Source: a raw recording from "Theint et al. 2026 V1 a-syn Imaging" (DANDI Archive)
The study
Lewy body dementias involve alpha-synuclein aggregates in cortical neurons and impaired visual perception. Thy1-jRGECO1a mice were injected in primary visual cortex (V1) with alpha-synuclein pre-formed fibrils, which seed aggregates, or a control solution, then imaged awake through a cranial window over the following months.

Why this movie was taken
It is one of many recordings made to compare spontaneous and visually evoked activity; nobody chose it for what it shows. Mouse 122, awake and head-fixed, upper layers of V1, 4 months after injection; the file does not say which injection. Two-photon imaging of jRGECO1a, which brightens when neurons and their processes fire; it does not report aggregates. Left: fluorescence. Right: the same field as dF/F over each pixel's 30th percentile, black 0% to white +60%; faint flickering grain is photon noise. By protocol, gratings in one of 8 directions were shown for 1 s with 3 s of gray between; onsets and directions are not in the file. The clip is 59.6 s, 150 frames, each averaging 4 raw frames (10 Hz), so brief events are blurred. Pixels 1.1 µm. Frames were rigidly aligned; motion in depth and bleaching are uncorrected.

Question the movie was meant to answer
Which cells or processes, if any, change in fluorescence during grating presentation, when, and by how much?

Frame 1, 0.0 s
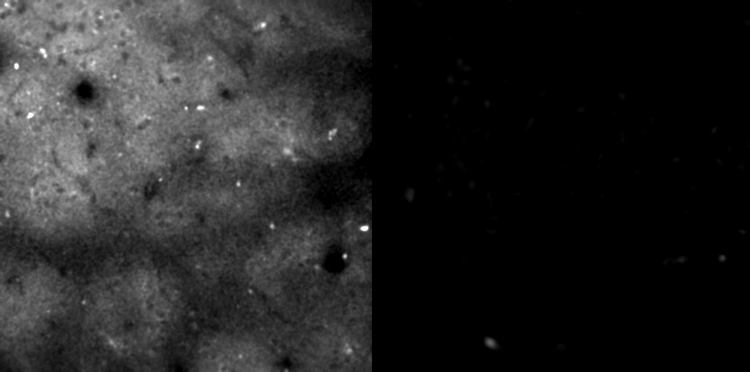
This is the upper cortex of an awake mouse's V1, where excitatory neurons carrying jRGECO1a under Thy1 mingle dendrites and axons into a dense neuropil. When a neuron spikes, voltage-gated channels admit calcium, which binds the indicator and brightens it; the signal rises within tens of milliseconds, and in layer 2/3 V1 cells of Thy1-jRGECO1a lines it halves again in about 0.11-0.18 s (PMC6181368, anesthetized). Many mouse V1 neurons prefer particular grating directions, so a grating should recruit a subset of cells and processes, while locomotion and arousal can drive broader activity. The experiment asks whether seeded alpha-synuclein alters this balance, but this animal's injection is unknown and aggregates are invisible here.

The labelled tissue is mostly diffuse neuropil, with few clearly outlined cell bodies. Blood vessels exclude the indicator, leaving round dark profiles where they probably dive through the plane, and the broad dim bands are probably shadows of surface vessels. The compact bright puncta that stay dark in dF/F are not above their own baseline; they may be indicator held in lysosomes, known in these mouse lines (PMC6181368), or lipofuscin.

The network is now largely quiet: neuropil sits below its own baseline, and only a roughly soma-sized spot low in the field, a fainter one to its upper left and a small spot at the right-hand vessel's edge are modestly elevated. One frame cannot tell firing from decay, nor grating from gray.

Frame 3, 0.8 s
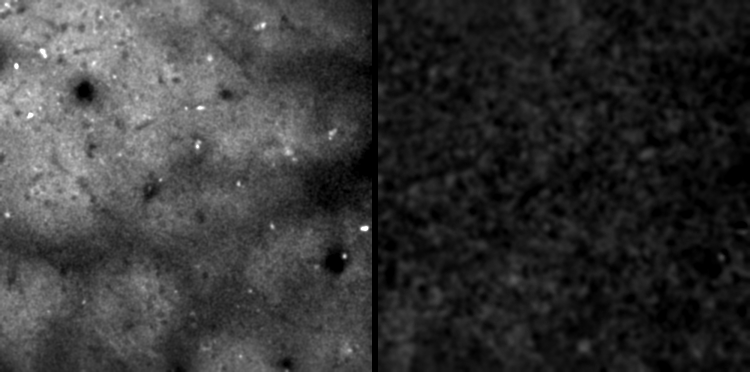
The labelled neuropil rises together: nearly the whole field goes from about 5% below baseline at 0.4 s to about 5% above it at 0.8 s, a larger change than dF/F displays because values below the floor are hidden. No sharply tuned subset of cells stands out, though a soma-sized spot low in the field is slightly brighter than its surroundings. The likely source is calcium in many dendrites and axons receiving shared drive, from a grating or from arousal and movement.

Movement of the tissue explains this rise poorly. The field does not visibly shift, and the compact bright puncta, which should dim if the brain moved in depth, keep their brightness. Locomotion or arousal could still be what excites V1, since neither was recorded in this file.

The brighter low spot seen at the start weakens by 0.4 s and is lost in the neuropil by 0.8 s, consistent with a calcium transient decaying.

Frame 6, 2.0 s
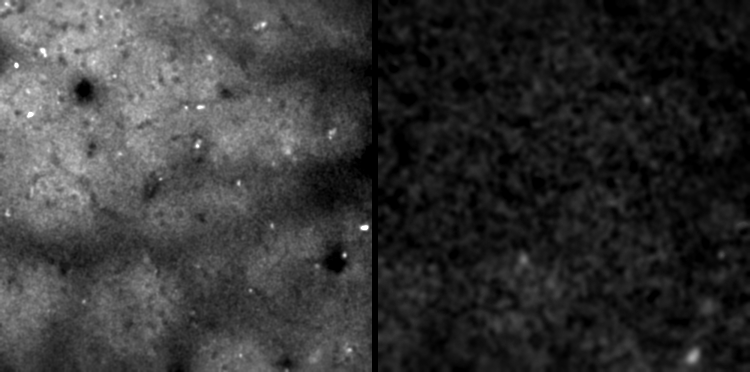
Individual neurons now fire on different schedules while the shared neuropil signal holds, easing only from about 7% to 5%. At 1.2 s a soma-sized spot near the left edge, absent at 0.8 s, rises to about 30%; it is weaker at 1.6 s and gone by 2.0 s, as expected if a brief spike burst let calcium in and pumps and buffers then cleared it. A second soma-sized source, low on the right and some way in from the corner, appears at 1.6 s and strengthens by 2.0 s to about 40%, so it probably kept spiking; a fainter spot above it is already fading.

The broad rise is still present at 1.2 and 1.6 s, then eases mostly in the upper field, leaving patchy elevation in the lower neuropil. Because the indicator decays within a few tenths of a second, a signal held for more than a second implies continuing input. These staggered onsets could be spontaneous firing or sparse visual responses; without stimulus times, neither can be assigned.

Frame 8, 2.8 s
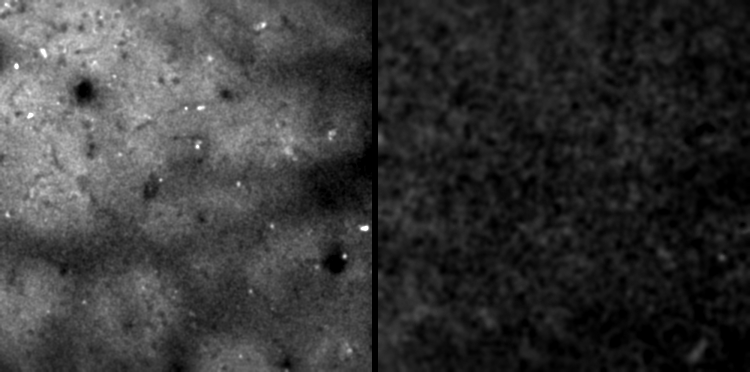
The most active neurons fall quiet, but the shared neuropil drive does not: the field stays roughly 4-6% above baseline. The soma-sized source low on the right loses most of its signal within 0.4 s of 2.0 s, so its spiking probably stopped or slowed sharply around then, leaving pumps and buffers to clear the calcium. A small spot low in the central field also weakens at 2.4 s and is lost by 2.8 s, and the left-edge cell flickers weakly at 2.4 s.

At 2.8 s a dim, oblique streak lies beside the place of the low right source rather than a compact spot. It may be a dendrite still holding calcium. A slight rise across the upper and left neuropil shows that shared input is continuing or being renewed. No new group of cells joins in, so nothing here marks a clear grating response.

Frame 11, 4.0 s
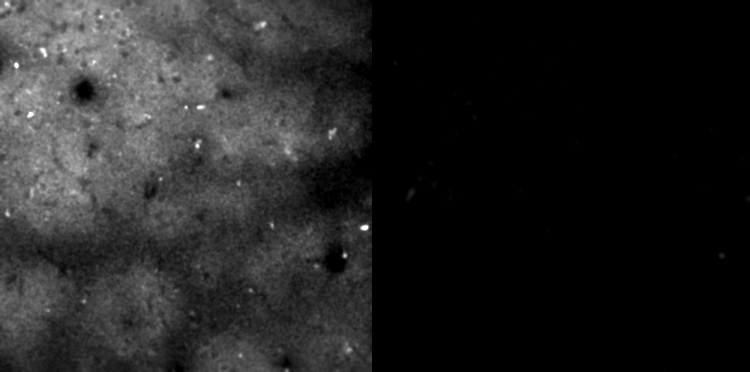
One neuron fires just before the surrounding network falls silent. At 3.2 s the left-edge cell that was active at 1.2 s jumps to about 40% above baseline, probably a short spike burst, with a possible faint process curving below it. Its signal falls quickly through 3.6 s and is a dim streak by 4.0 s, as expected if calcium is being cleared. A weaker spot low on the left also appears at 3.2 s but is gone by 3.6 s, and the streak on the lower right is lost then too.

Nearly all the neuropil drops from about 7% above its 30th-percentile level at 3.2 s to 6% below it at 3.6 s and almost 9% below by 4.0 s. Many axons and dendrites probably lost shared drive together, because arousal waned or because something cut off ongoing activity. The compact bright puncta keep their brightness through the fall, which argues against a change in laser power or focus. A single cell firing before this drop is not a recognisable grating response.

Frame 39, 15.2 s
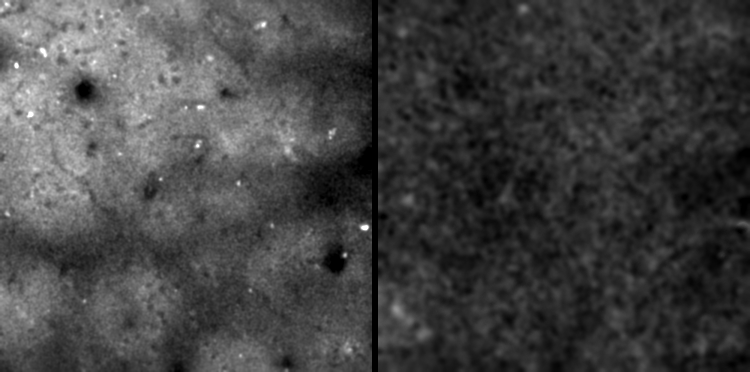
The neuropil goes through repeated collective rises and falls. It peaks at roughly 10% at 6.0 s and drops to or below its floor at 7.6 s; it climbs again slowly, is still raised at 11.2 s, drops within 0.4 s to below its floor, and then climbs unevenly to about 11% at 14.8 s. The falls at 3.6, 7.6 and 11.6 s are 4 s apart, the length of the stimulus cycle, so stimulus-linked drive now deserves weight. The cortex keeps its place in the field during the raised periods, which makes gross movement a weaker explanation, but arousal remains possible.

Individual neurons show clearer activity. A cell at the upper edge jumps to about 45% with the 6.0 s peak and decays over the next second. A source near the left edge is active at 12.8-13.2 s and brightens again at 14.8 s; it sits about 10 µm from the cell that fired at 3.2 s, so it is probably a neighbour or another part of that cell. Two lower-left spots also rise at 14.8 s, the brighter to about 45%, and the brighter is weaker by 15.2 s. Their joint rise suggests shared input, but unknown onsets prevent calling it a grating response.

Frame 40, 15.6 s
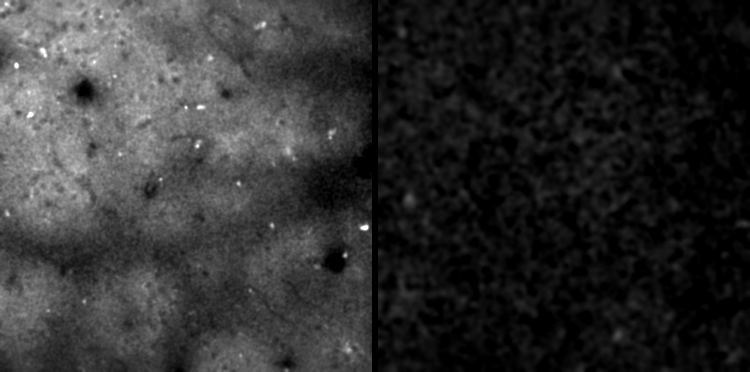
The neuropil falls together again, from roughly 10% above baseline at 15.2 s to 2-3% at 15.6 s. This is 4 s after the 11.6 s drop and 12 s after the first, so the timing fits the 4 s stimulus cycle better. Drive ending with a grating is plausible, as is a grating cutting off ongoing activity; the phase of the cycle remains unknown. In either case the indicator is fast enough to show the loss within 0.4 s.

Screen light leaking into the detector is less likely, because the dim vessel shadow was not proportionally more elevated before the fall. A change in laser power is also unlikely, since the bright puncta do not dim with the neuropil.

The left-edge source stays faintly above its surroundings, while the lower-left pair is almost lost, as expected of decaying transients. A faint spot low in the field stands out, perhaps only because the neuropil around it dimmed. No tuned group emerges.

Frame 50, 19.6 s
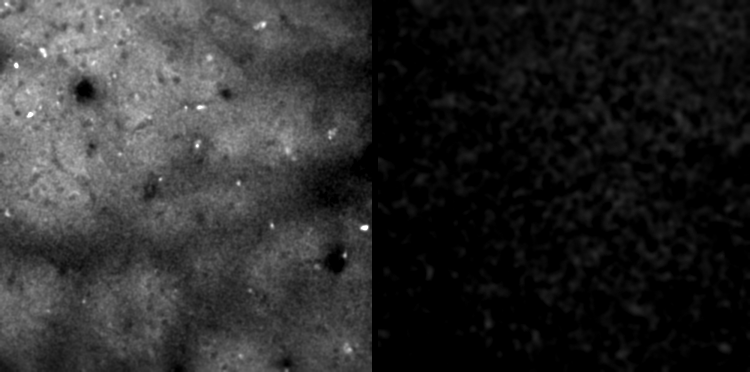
The neuropil stays quiet for about 2 s, then rises and falls together again, which strengthens the case for stimulus-linked drive. It lies near its floor from 16.4 to 17.6 s, dips further at 18.0 s, begins a patchy rise at 18.4 s, reaches roughly 6-7% across almost the whole field at 18.8 s, and is back at baseline by 19.6 s. This peak comes 4 s after the 14.8 s one, so many axons and dendrites probably received brief shared input. The elevation at 2.8-3.2 s fits the same rhythm, but the rise at 0.8 s does not and may have accompanied arousal.

One small, possibly soma-sized source near the lower edge, left of centre, brightens at 18.4 s to about 25%, just before the common peak, and is no longer distinct at 18.8 s. A different site above it flickers to about 22% at 19.2 s as the neuropil falls. The signal falls most completely at lower left. Without onsets, a grating response remains probable rather than shown.

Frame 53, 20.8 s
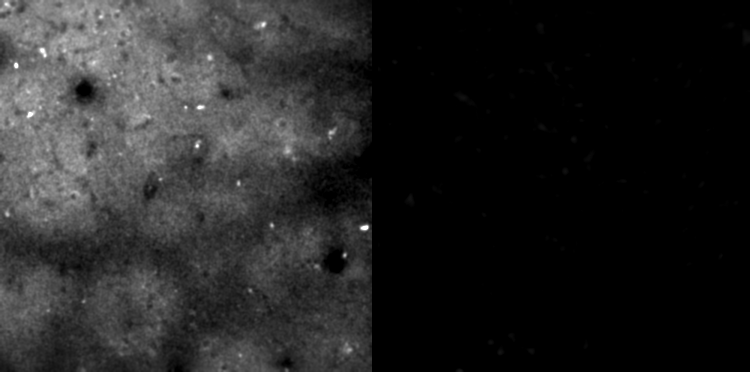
The network falls silent, as the shared neuropil signal keeps sinking past its baseline to about 9% below it at 20.4 s before starting to recover at 20.8 s. Almost the whole field is at or below the floor through 20.8 s, and no soma-sized source stands out. The decline from the 18.8 s peak takes about 1.6 s and is steady rather than exponential. Since calcium and indicator clear within a few tenths of a second, the shared input was probably winding down, or being held down, over that whole period.

This quiet phase begins about 4 s after the one at 15.6-16.4 s, so the rhythm still fits the stimulus cycle, though whether the silence is gray screen or suppression by a grating cannot be told. The bright puncta do not dim as the neuropil sinks, so loss of focus or laser power is not an adequate explanation. The scattered specks at 20.8 s are no more than noise, and signals below the floor are hidden, so weak firing cannot be excluded.

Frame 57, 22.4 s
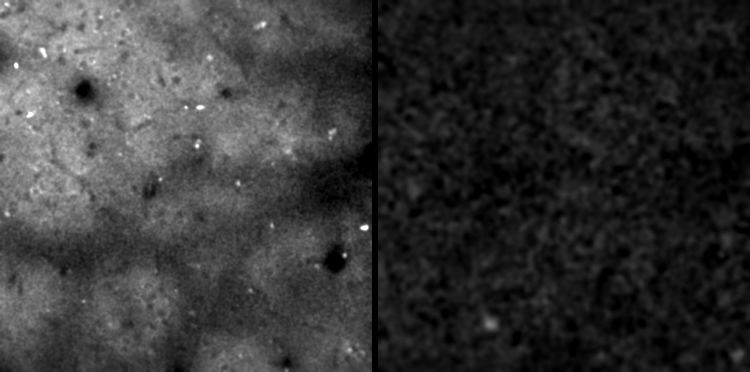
The neuropil slowly regains activity, and one neuron fires as it does so. Faint patches at 21.2 s spread across the field and reach about 5% by 22.4 s, so many dendrites and axons are probably receiving weak shared input again. This gradual climb starts more than a second before the next peak expected at about 22.8 s, so the early part may be spontaneous, arousal-related or a recovery from whatever silenced the network.

A soma-sized source low in the field, left of centre, emerges diffusely at 22.0 s and is compact at roughly 30% by 22.4 s. It lies about 30 µm from the source seen at 18.4 s and so is another cell, but it matches the site that flickered at 3.2 and 19.2 s. Firing late in the rise each time makes it a candidate for stimulus-linked activity, though three events could coincide. A small spot near the right-hand vessel peaks at 22.0 s and fades as calcium clears.

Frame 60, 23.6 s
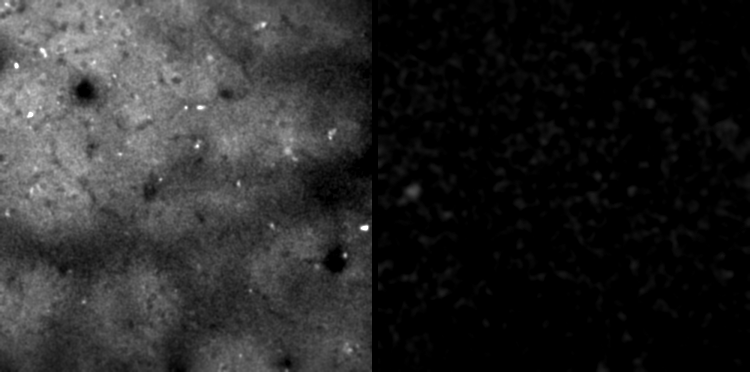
The shared neuropil signal collapses again. It holds at roughly 4% through 22.8 and 23.2 s, then falls to its floor across nearly the whole field by 23.6 s. That is about 4 s after the previous fall, so the ends of these elevated periods now repeat in step with the stimulus cycle more reliably than their starts: no distinct peak appears at the expected 22.8 s. Loss of visually driven input would fit, and so would suppression of ongoing activity by a grating. The bright puncta hold steady through the drop, which gives movement in depth little support.

The low neuron active at 22.4 s is indistinct by 22.8 s, as expected after a brief burst with so fast an indicator. As the neuropil dims, a soma-sized source near the left edge, barely visible at 22.4 s, reaches roughly 20%; it is the cell that fired at 1.2 and 3.2 s. It brightens against the general fall, which suggests fresh spiking, but grating tuning cannot be assigned.

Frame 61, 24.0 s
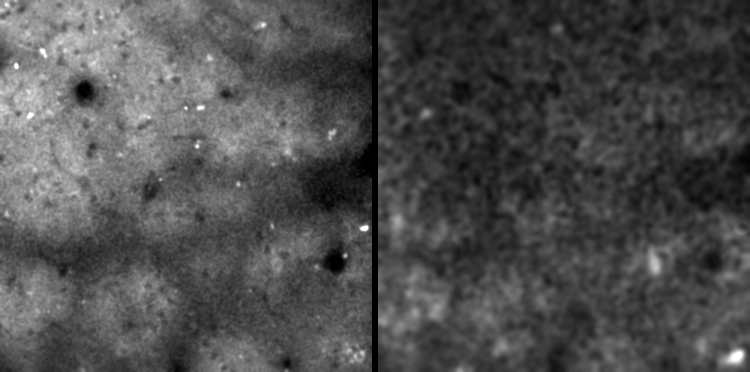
The network reactivates abruptly: within 0.4 s, neuropil across the whole field goes from its floor to roughly 14%, highest at lower left. Two compact, soma-sized sources stand well above it, one at the lower right corner at about 60% or more and an elongated one beside the right-hand vessel at nearly 50%. Rises this large and local most likely reflect spike bursts, with many dendrites and axons sharing input. The corner cell is about 50 µm from the source active at 1.6-2.0 s, so it is a different neuron. The left-edge source of 23.6 s is lost, and the spot now below it lies too far away to be the same cell.

The shadowed tissue brightens least and the lower-left tissue most, which argues against stray light spread evenly over the field. The compact bright puncta dim by about 6%, however, so the brain may have moved with a body movement, and that shift could distort part of the neuropil rise.

This moment falls in a phase of the 4 s cycle that was silent around 4, 12, 16 and 20 s. That makes arousal, movement or spontaneous activity more likely here than stimulus-locked drive.

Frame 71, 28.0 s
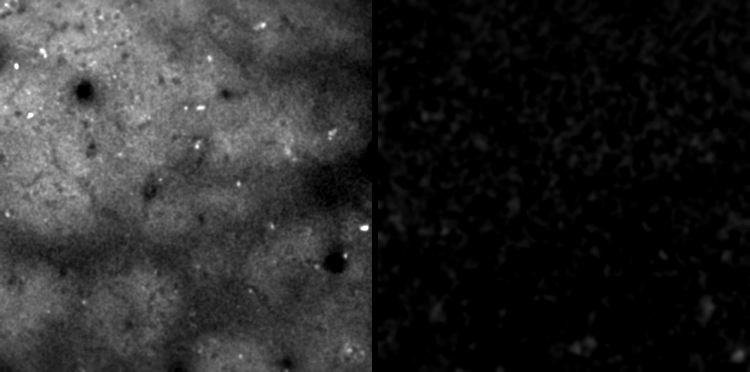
The shared activity of 24.0 s is brief: the neuropil is down to about 2% by 24.8 s and the lower-right corner cell has lost most of its signal, consistent with clearance after a short burst. Two lower-left spots then stand at roughly 30-40%, joined by a faint arc. The outer one occupies the place of the brighter 14.8 s spot, but the inner one is newly active. Both fade by 25.2 s and fire again, the outer at 25.6 s and the inner at 26.4 s, so they are probably two neurons on separate schedules.

A compact, soma-sized source low in the field begins faintly at 25.2 s, is strong by 25.6-26.0 s and again at 26.8 s (about 40%), and fades by 27.2 s. It probably kept spiking, starting before the neuropil rose.

The neuropil reaches about 8% at 26.8 s, then falls through 27.6 s to near its floor at 28.0 s. This fits the 4 s rhythm, restoring some weight to stimulus-locked drive and making 24.0 s look like an extra event. Streaking near the right-hand vessel at 27.2 s suggests some movement then.

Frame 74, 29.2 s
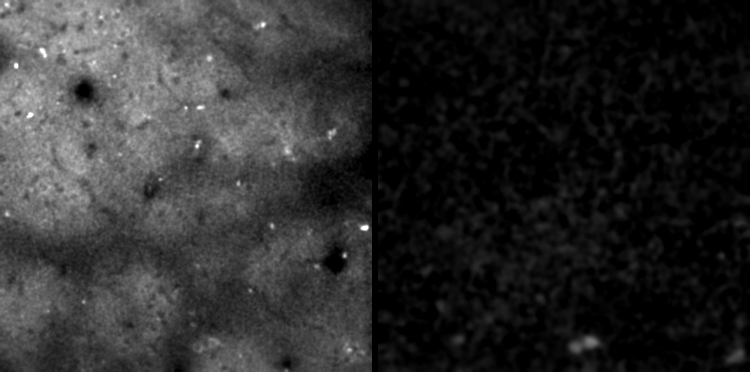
Two adjacent sources low in the field become active while most of the network stays quiet. Both are barely visible at 28.0 s. The right one rises first, to roughly 35% by 28.4 s, and the left one, the cell that fired at 25.6-26.8 s, matches it by 28.8 s; both are weaker by 29.2 s, the left more so. An indicator this fast would fade within a few tenths of a second after one burst, so a signal held for about 0.8 s in the right cell suggests repeated spiking. Their unequal rise suggests two neighbouring neurons sharing input, though a soma and its dendrite could look similar. So large and local a rise is hard to explain by movement.

The neuropil gains only a percent or two, as faint patches in the lower field by 29.2 s, and the lower-right corner source flickers near its detection limit. This phase of the 4 s cycle was also quiet near 16-17 and 20 s, so the pair fired while shared drive was low; whether the screen then showed gray or a grating is unknown.

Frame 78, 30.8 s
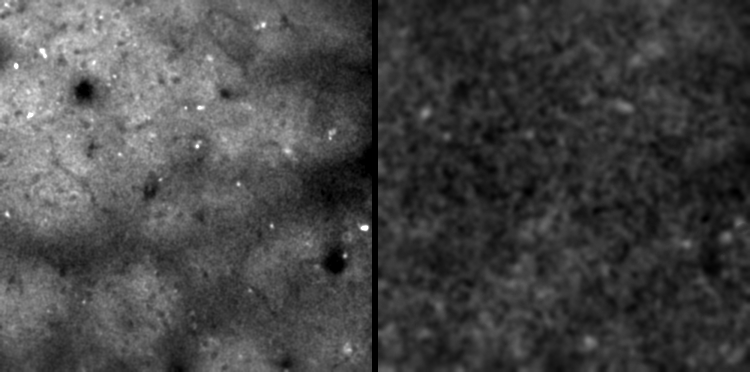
The shared neuropil drive returns on the 4 s rhythm, and one neuron that was already active peaks with it. The neuropil stays near its floor through 29.6 s, gains faint patches by 30.0 s, then reaches about 8% across the field by 30.4 s and is still climbing, at 11%, at 30.8 s, as the earlier peaks predicted. The fine structure of the tissue matches its usual appearance a little less well as the signal climbs, so some movement may accompany the shared input to many axons and dendrites.

Of the low pair, the left source is lost by 29.6 s while the right persists, strengthens to about 50% at 30.4 s and drops sharply by 30.8 s. Their separate declines favour two neurons. The right one's firing began before the shared rise, so only its final increase is a candidate grating response.

The inner lower-left cell of 24.8 s reappears at 30.4 s at about 30%. Small spots in the upper field and near the right-hand vessel emerge at 30.8 s.

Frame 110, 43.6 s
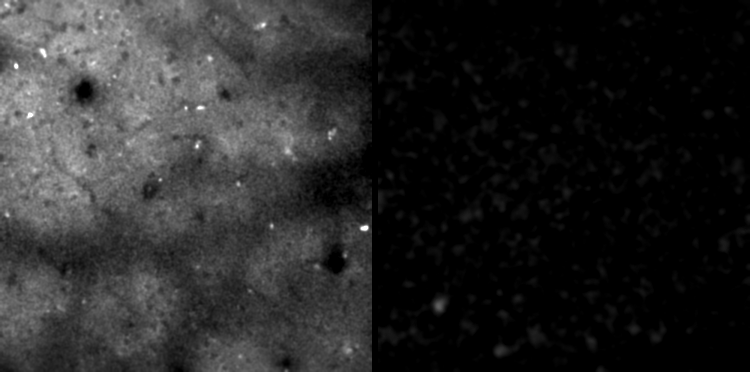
The shared rise crests and ends, smaller ones follow, and one lower-left neuron then sustains activity for nearly 3 s. The neuropil peaks at about 13% at 31.2 s and is back to 2-3% by 32.0 s, while the inner lower-left cell reaches about 60% and the lower-right corner cell above 40% at 31.6 s; a source at the right edge stays raised from 30.4 to 33.6 s. A further peak of 8-9% at 35.2 s collapses within 0.4 s. Between these peaks a cell at the lower edge reaches about 50% near 33.6 s while the neuropil around it is nearly flat.

The inner lower-left cell returns faintly at 40.8 s, jumps to roughly 40% at 41.6 s, stays at 30-40% through 43.2 s and is weaker by 43.6 s. A single burst would have cleared within a few tenths of a second, so it probably kept spiking, starting before the shared rise and longer than a 1 s grating.

The neuropil fades slowly to its floor at 41.2 s, returns first in the lower field, holds only about 5% at 42.4-43.2 s and drops to its floor by 43.6 s. The falls near 31.6-32.0, 35.6 and 43.6 s keep the 4 s rhythm, which strengthens stimulus-linked drive; the cycle near 39.6 s shows only a gradual decline.

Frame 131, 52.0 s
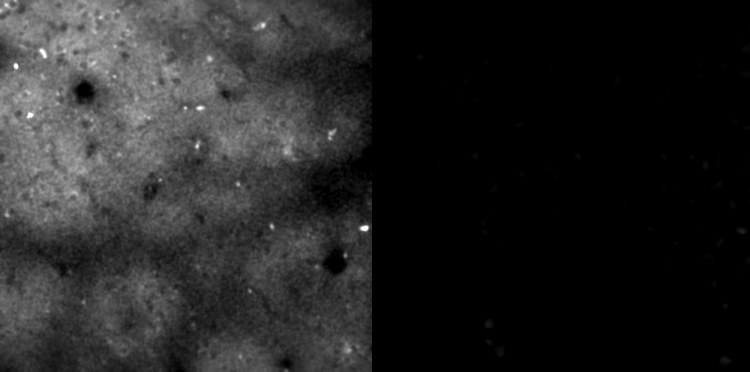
The shared neuropil signal makes two rises and two abrupt falls, and the first recruits some of the brightest cells so far. From 46.0 s the field rises to about 8% at 46.4 s and stays raised through 47.2 s, while a left-side cell and the lower-right corner cell reach 60% or more and the left-edge cell of 3.2 s about 55%. By 47.6 s the neuropil is 5% below baseline and most of these signals are gone, the left-side cell fading last. Movement or arousal may accompany this burst, since the fine structure blurs during it. Before it, the lower-left cell had fired on to 44.8 s.

Silent at 48.0-48.4 s, the neuropil gains faint patches at 48.8 s, climbs slowly to about 5% by 50.8 s and drops below its floor by 51.6 s, exactly 8 s after the 43.6 s fall. The falls keep the 4 s rhythm better than the rises. Since the elevation outlasts a 1 s grating, the fall could as well follow grating onset, if the stimulus suppresses ongoing activity, as grating offset.

The left-side cell fires again at 48.8-49.2 s, the corner cell near 49.6 s and a lower-left source at 50.0 s. The low, left-of-centre cell of 22.4 s reaches about 40% at 51.2 s and stays distinct through the collapse before fading to faint spots at 52.0 s. This staggering suggests sparse, separate firing, not one tuned group.

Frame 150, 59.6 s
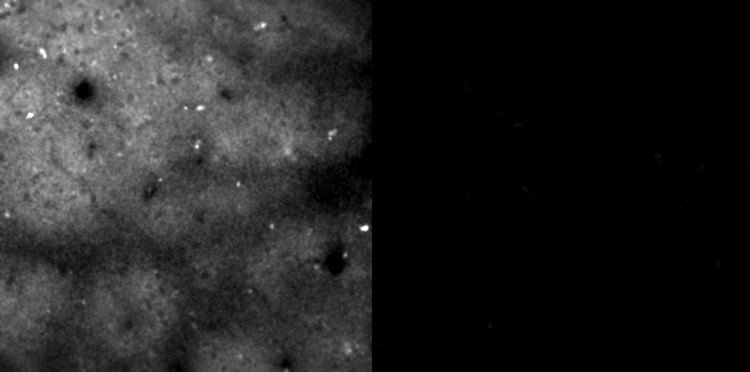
The shared neuropil signal makes small rises and a final abrupt fall. It reaches about 5% at 55.2 s and is lost by 56.0 s, recovers to only about 2% by 58.4-59.2 s, and drops to more than 7% below baseline at 59.6 s, 8 s after the 51.6 s fall. Cycle-linked input, perhaps suppression at grating onset, fits this timing, though the elevation before it is slight. The fine structure of the tissue blurs a little around 55-56 s, so movement may contribute to that peak.

Individual neurons give clearer calcium events. The lower-right corner cell fires at 52.8 s (about 37%) and again at 55.6 s (about 50%), declining while the neuropil stays quiet. Two lower-left neurons then brighten: the right peaks at about 45% at 57.6 s and the left, the cell active for nearly 3 s from 41 s, at about 35% at 58.0 s, so they probably spiked separately. Different nearby sources appear at 59.2 s, one matching the spot left at 52.0 s.

Overall, sparse cells change by 20-60% and the neuropil peaks 2-15% above baseline and falls as much as 9% below it, but without onsets no cell can be called grating-responsive.

